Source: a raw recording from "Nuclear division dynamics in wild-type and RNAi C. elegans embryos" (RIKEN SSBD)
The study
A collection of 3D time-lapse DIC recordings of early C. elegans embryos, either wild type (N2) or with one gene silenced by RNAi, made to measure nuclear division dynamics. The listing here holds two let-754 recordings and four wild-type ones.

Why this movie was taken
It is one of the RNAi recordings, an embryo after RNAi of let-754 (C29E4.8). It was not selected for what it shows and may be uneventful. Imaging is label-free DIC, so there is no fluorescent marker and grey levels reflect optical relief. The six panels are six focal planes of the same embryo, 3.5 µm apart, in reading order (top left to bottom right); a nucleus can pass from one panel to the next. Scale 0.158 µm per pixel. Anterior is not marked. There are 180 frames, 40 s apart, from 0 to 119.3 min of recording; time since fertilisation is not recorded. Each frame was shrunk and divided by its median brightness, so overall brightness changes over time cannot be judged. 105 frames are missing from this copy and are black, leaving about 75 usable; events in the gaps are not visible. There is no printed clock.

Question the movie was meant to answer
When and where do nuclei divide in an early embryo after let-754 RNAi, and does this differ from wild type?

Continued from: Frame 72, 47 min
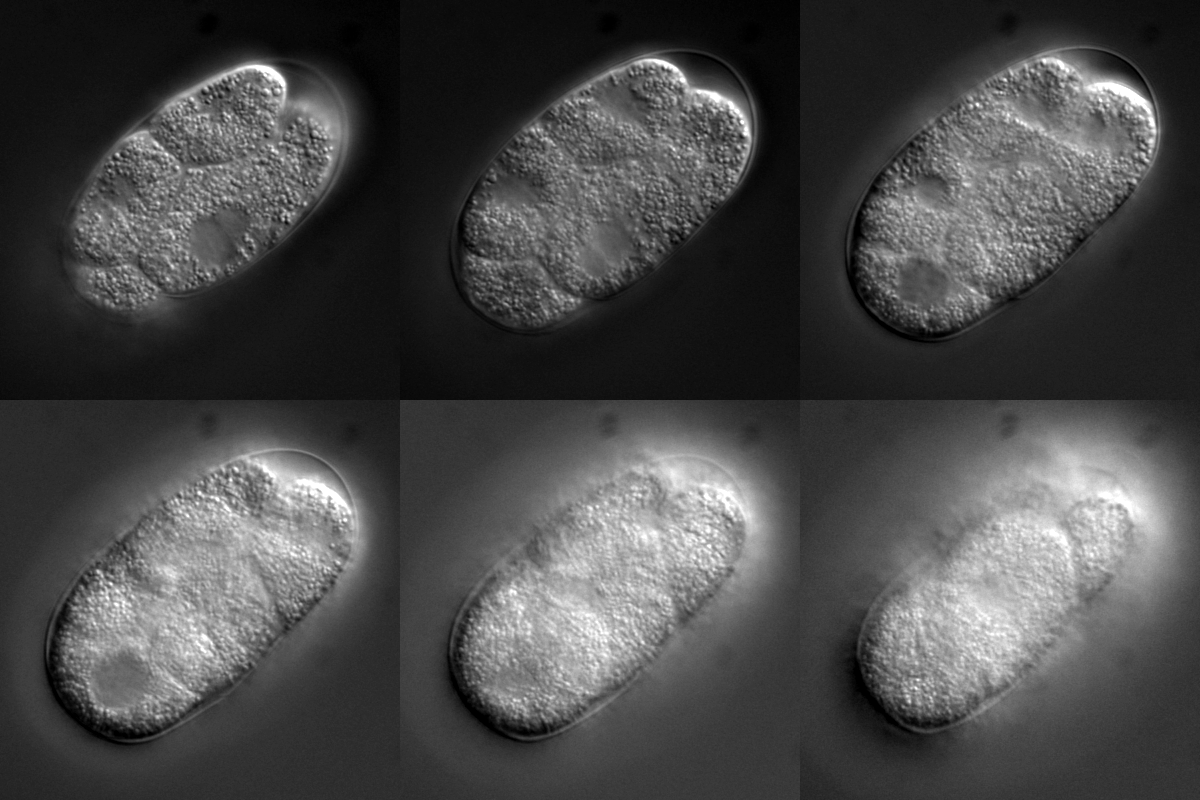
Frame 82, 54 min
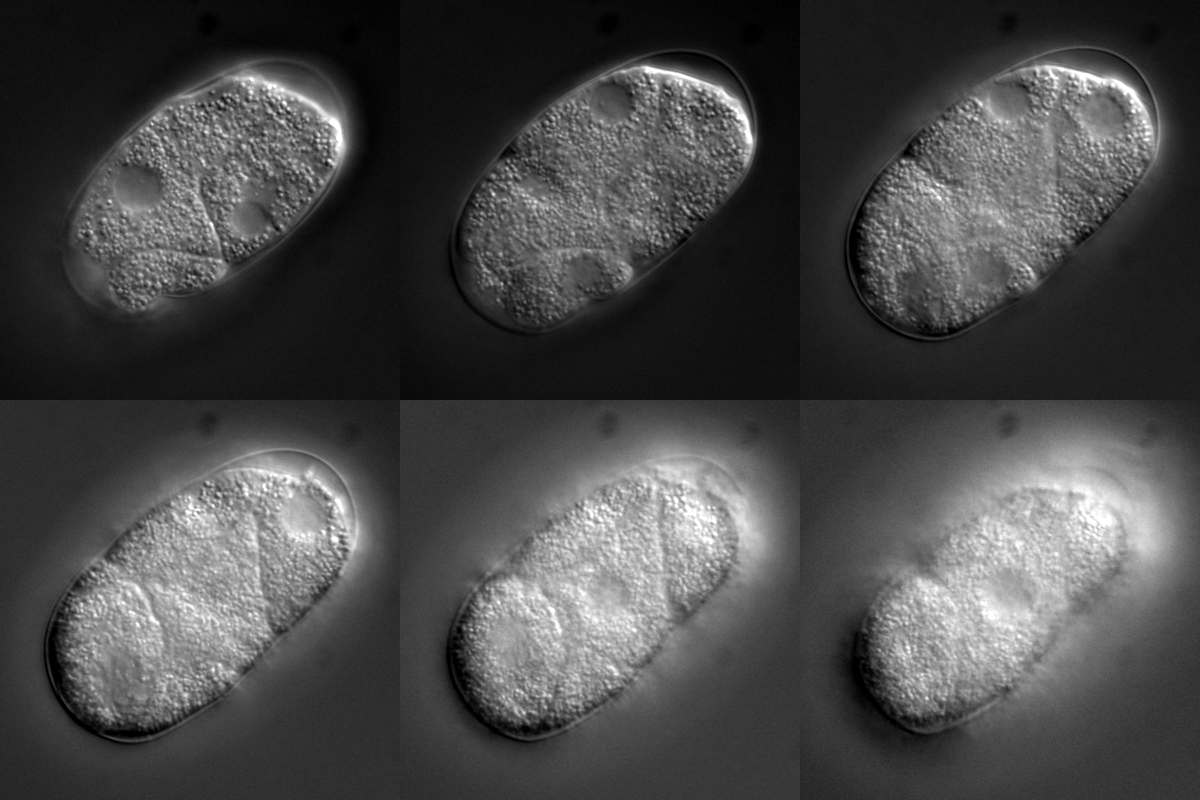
EMS has divided, making this a seven-cell embryo, and P2 has entered mitosis. At 51 min, two clear zones lie along the presumed ventral side; by 54 min they have become round nuclei, one toward the head and one near P2. These are most likely MS and E, so EMS divided roughly along the embryo's long axis. That supports my earlier spindle guess and fits wild-type P2 signaling, but DIC cannot show their fates.

P2's nucleus is still round and about 8–9 µm wide at 51 min. By 54 min it has given way to a drawn-out clear zone with small separate patches, spread over at least two planes in an elongated cell. Its spindle is therefore already assembled, probably in metaphase or early anaphase; no furrow is visible.

ABp's division is now clear: its presumed daughters hold nuclei in the shallowest and deepest planes, a largely left–right separation. ABa's notch has flattened as its daughters press together, and their nuclei differ little in depth, weakening my left–right reading of that division. Division order still gives no sign that let-754 RNAi has disrupted the lineage, even though the pace is slow.

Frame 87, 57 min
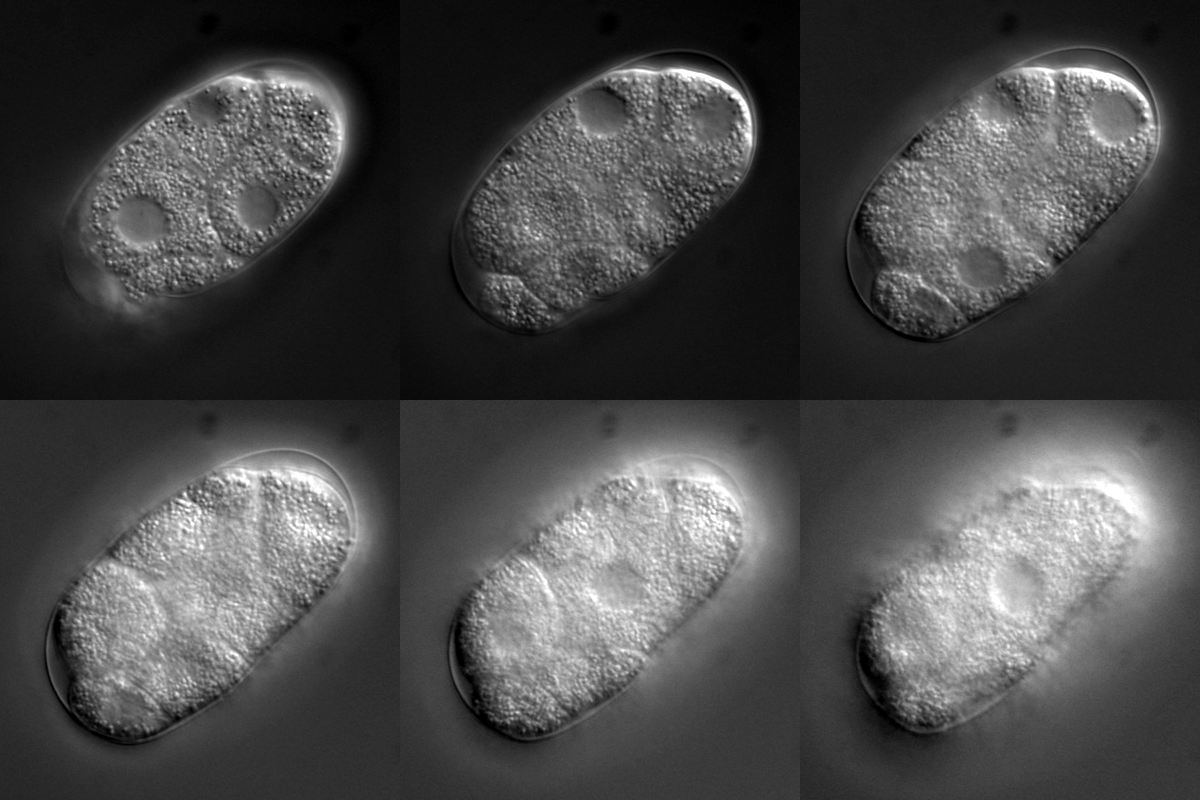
P2 has divided unequally, bringing this embryo to eight cells. By 55 min a cleft has formed at the posterior surface. By 57 min it sets off a small cell at the posterior tip, beside E, from a larger, rounded cell spanning deeper planes. These are probably P3 and C respectively. Each contains a clear zone, consistent with late mitosis or nuclear reformation, although C's is faint.

In wild type, P2 reverses its polarity so that the germline daughter P3 is born next to E; the smaller cell's position here fits that, but DIC cannot show germline factors.

E and the presumed MS now have larger, rounder nuclei, and the AB granddaughters also keep clear nuclei, so these cells are in interphase. E's nucleus is now clearest slightly deeper, probably as neighbours settle around it. P2 divided last, as in wild type, so let-754 RNAi has still not visibly disrupted lineage order.

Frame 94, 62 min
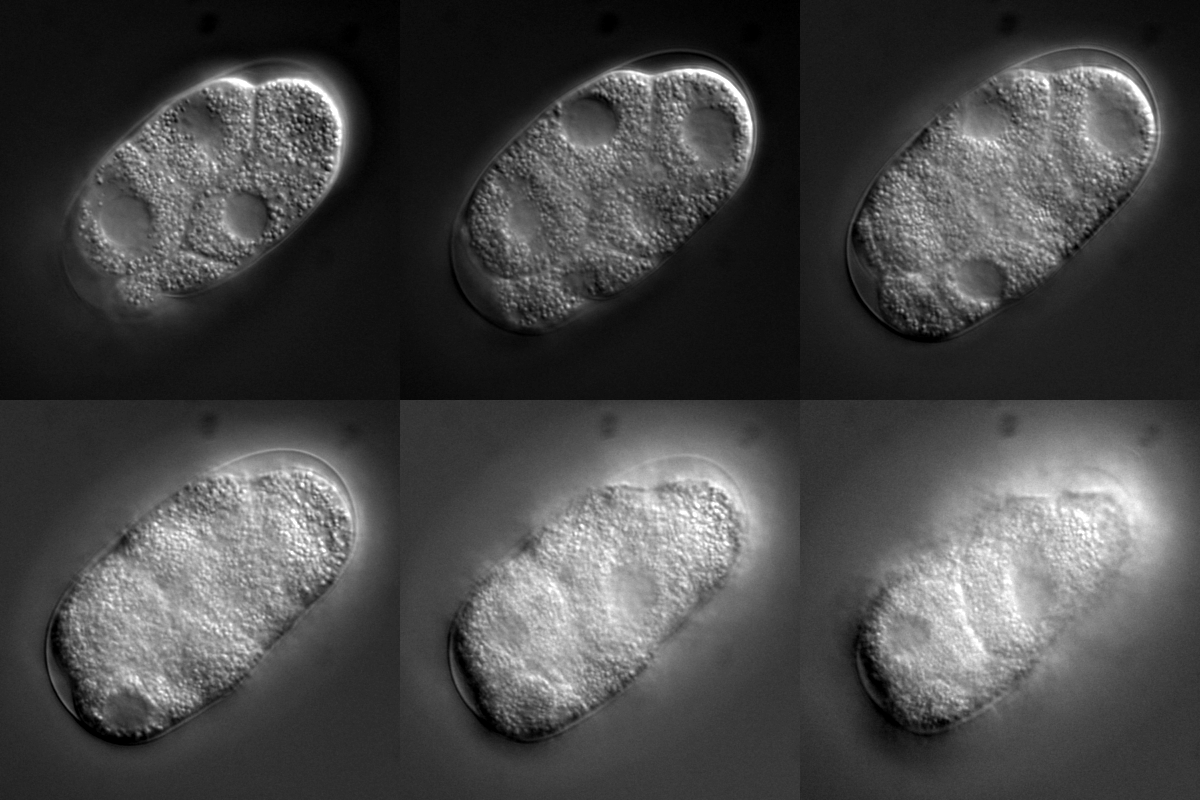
The embryo stays at eight cells: the newborn P2 daughters leave mitosis while the four AB granddaughters move through interphase toward their next division. P3's clear zone becomes a round, sharply bounded nucleus by 61 min, and C's nucleus becomes visible in the two deepest planes, so nuclear envelopes have reformed in both. This confirms P2's division. C also loses its rounded outline and presses against the deep ABp daughter, while P3 spreads more broadly under the shallow one, probably as mitotic cortical tension falls and adhesion extends the contacts.

The AB nuclei enlarge, most clearly in both ABa daughters. The shallow ABp daughter's nucleus now extends into the second plane and its edge looks softer, perhaps approaching prophase, but depth movement could also explain this and no spindle is evident. The notch between the ABa daughters reopens, perhaps as they round up before mitosis. E and MS keep intact nuclei. In wild type the AB cells also divide next, so let-754 RNAi still shows no visible arrest.

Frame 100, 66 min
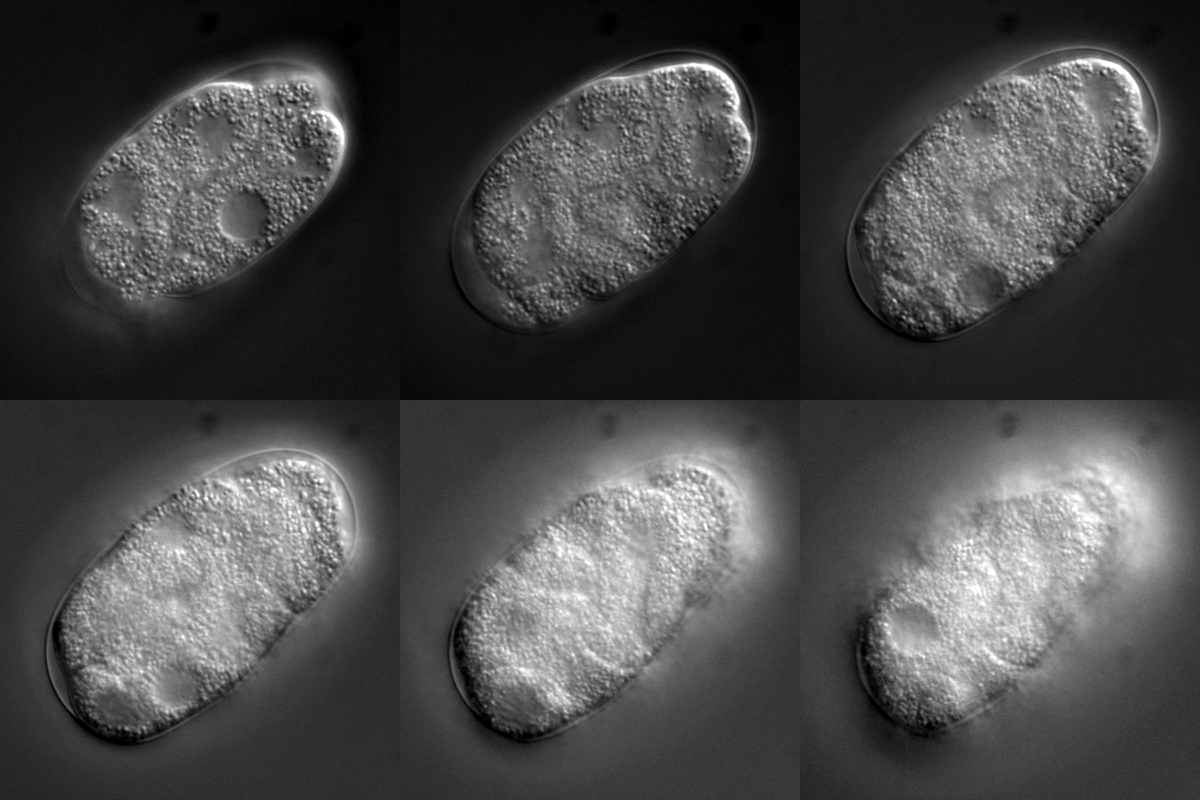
The AB lineage has entered its next mitotic round together, while MS, E, P3 and C remain in interphase. At 64 min both ABa daughters still hold recognisable nuclei, but the shallow ABp daughter's nucleus is already drawn out and soft-edged, supporting my earlier prophase suggestion. By 66 min it has become a long, irregular clear band, probably a spindle near anaphase.

The anterior ABa daughter goes furthest visibly: a new notch cuts into its anterior surface, with clear patches on either side at different depths, so it is probably cleaving obliquely. The other ABa daughter has replaced its round nucleus with smaller patches at several depths, suggesting late mitosis, without a resolved furrow. The deep ABp daughter's nucleus is no longer distinct, though blur in those planes limits its staging.

MS and E keep smooth nuclei, and C's enlarges. AB divisions remain nearly synchronous, about 20 min after the last round. The same interval is about 14–16 min in four wild-type recordings of this set, so the slow pace persists. Gradual wild-type lengthening does not explain it, though temperature or embryo-to-embryo variation could as well as let-754 depletion.

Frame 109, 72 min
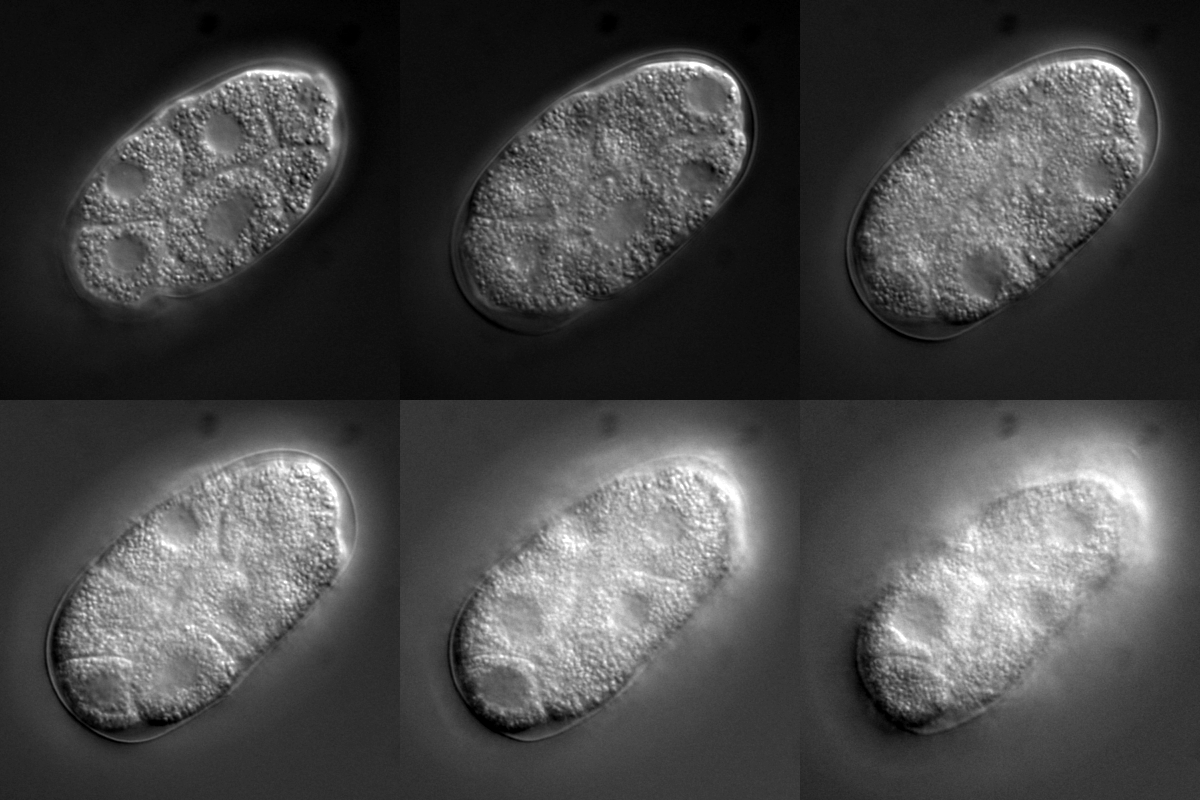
The four AB granddaughters have completed their division, bringing this embryo to about twelve cells, and the EMS daughters are now approaching mitosis. At 68 min the anterior surface is deeply notched and a furrow cuts across the shallow ABp daughter, which by 70 min has become two cells with round nuclei on either side of a clear boundary. That confirms the band at 66 min as a late spindle. By 72 min I can trace eight AB nuclei through the depth. The deep ABp daughter therefore probably divided too, although blur hides its furrow. The notches shallow as the daughters press together, as after earlier rounds.

MS's round nucleus becomes larger and less sharply bounded by 72 min, and E's clear zone also broadens in the fourth plane. Both are probably in prophase or starting nuclear envelope breakdown, but no spindle is resolved. P3 and C keep intact nuclei. In wild type, MS and E also follow the AB cells, so let-754 RNAi still shows no obvious change in order.

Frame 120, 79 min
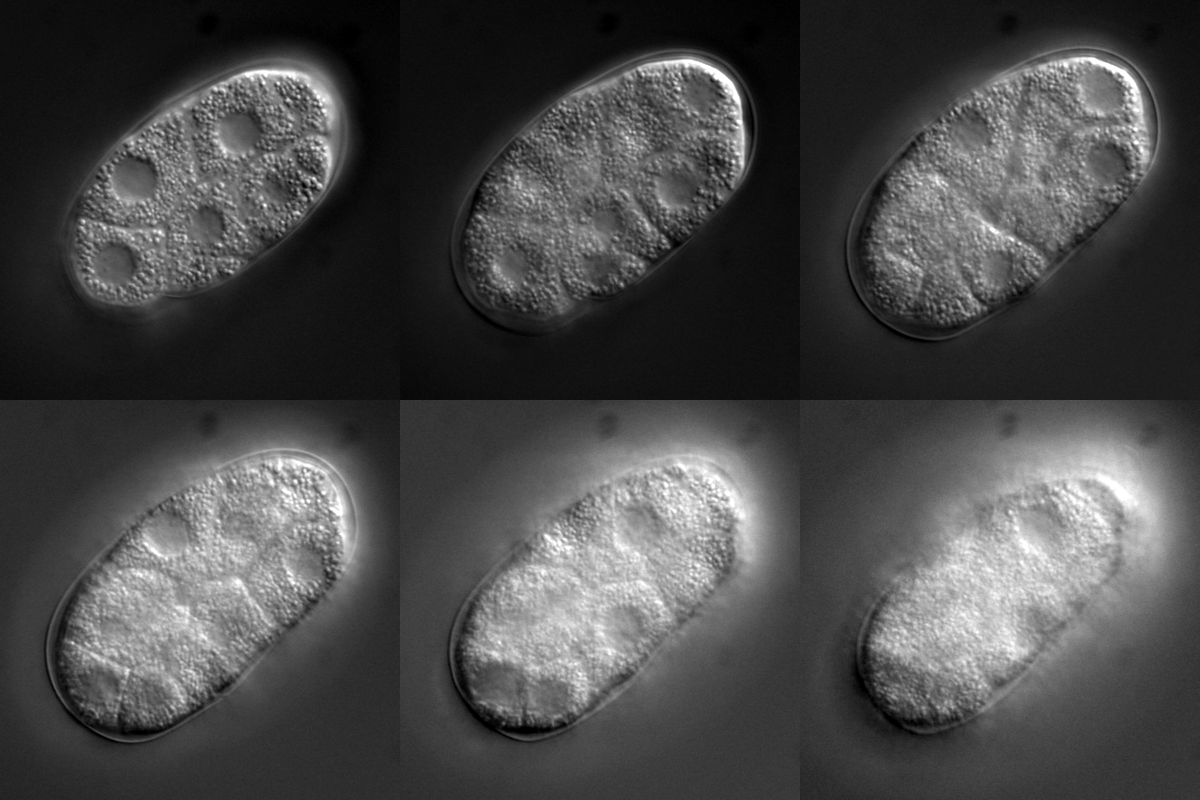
MS and E have divided almost together, bringing this embryo to about 14 cells. At 77 min a notch cuts the ventral surface between two nuclei in the former MS territory; by 79 min a clear boundary separates them as anterior and posterior daughters, probably MSa and MSp. E's single nucleus is replaced by two behind them, one shallow and one deeper, so E probably divided obliquely, although its furrow is less well resolved. These divisions support the prophase reading at 72 min.

Most AB cells remain in interphase with round, sharply bounded nuclei, and the anterior notches have smoothed as the daughters press together. The large, deep posterior cell instead rounds up and loses its nuclear outline, entering mitosis. Its nucleus has stayed in the same deep posterior territory since P2 divided, swelling to about 6 µm by 74 min, so this is most likely C. P3 still keeps its nucleus at the posterior tip, side by side with the deeper presumed E daughter. MS and E followed by C is wild-type order, with no visible let-754 arrest.

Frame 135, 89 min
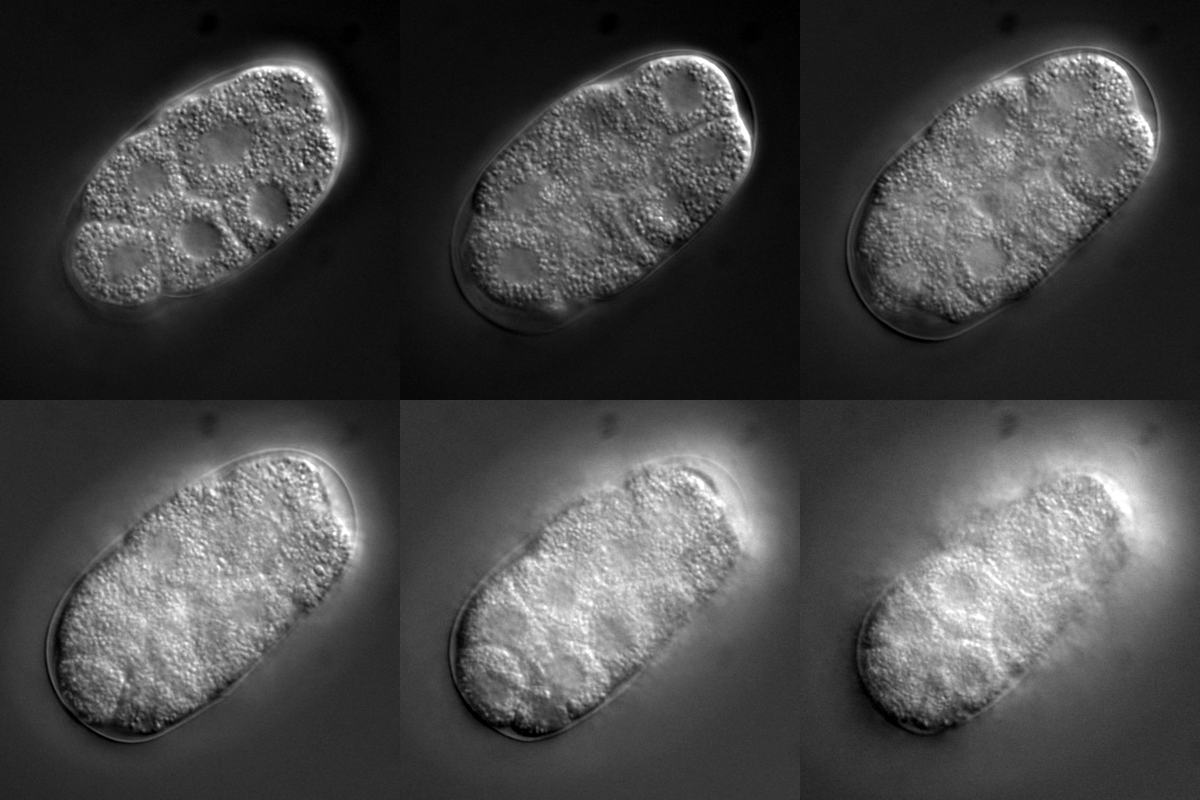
The eight AB cells are entering their next mitotic round, after C has completed its own division and while P3 is dividing. C had no nuclear outline at 79 min. By 81 min clear zones have separated within its territory, and by 86–89 min two nuclei lie there in the deeper planes, probably Ca and Cp, giving about 15 cells. P3's nucleus is sharp until 81 min, blurs by 85 min and is lost by 86 min. By 89 min a furrow is pinching a small cell from a larger rounded one, on the side next to the deep E daughter. The germline cell is therefore again dividing unequally, probably into the somatic D and a smaller P4, last of the founder cells as in wild type.

Most AB nuclei are still round and sharply bounded at 86 min. By 89 min several have become broad, blurred clear zones at both ends and in several planes, probably as their envelopes break down; no AB furrow is evident. The presumed MS daughters keep crisp nuclei, so lineages remain out of phase. The embryo also pulls away from the anterior eggshell, perhaps as AB cells round up. AB re-enters mitosis just over 20 min after its last round, giving no sign of let-754 arrest.

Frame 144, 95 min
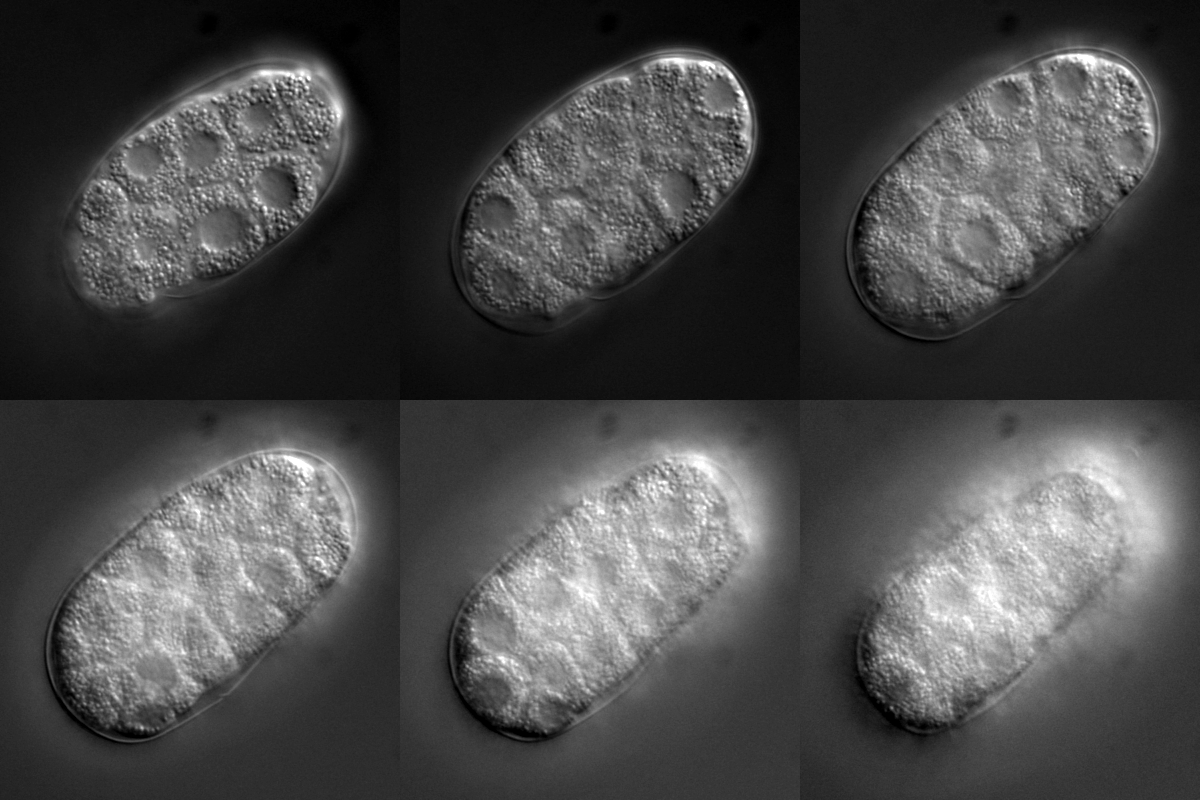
The AB lineage has divided again, taking the embryo to about 24 cells if every AB cell took part, while the presumed EMS descendants stay in interphase. At 91 min, new notches cut the surface and cell boundaries appear where nuclei had blurred at 89 min. By 95 min, smaller round nuclei lie in separate cells, including a row of three along the side opposite the MS cells, so many AB daughters have rebuilt their envelopes. Blur in the deepest planes prevents a full AB count.

P3's division has also finished. By 91 min a clear boundary separates a larger daughter, probably D, with a reformed nucleus, from a small cell tucked beside the deep E daughter, probably the germline cell P4.

Both presumed MS daughters keep large, sharply bounded nuclei. The two E daughters behind them also keep theirs, and the shallower one becomes clearer in a rounded cell outline that still reaches the ventral surface; none has visibly divided. In wild type Ea and Ep soon ingress, but no ingression is evident here.

The gap at one eggshell end narrows again, probably as cells relax and flatten after mitosis. Reforming AB nuclei about 24 min after the last round fits gradual cycle lengthening, with no let-754 arrest.

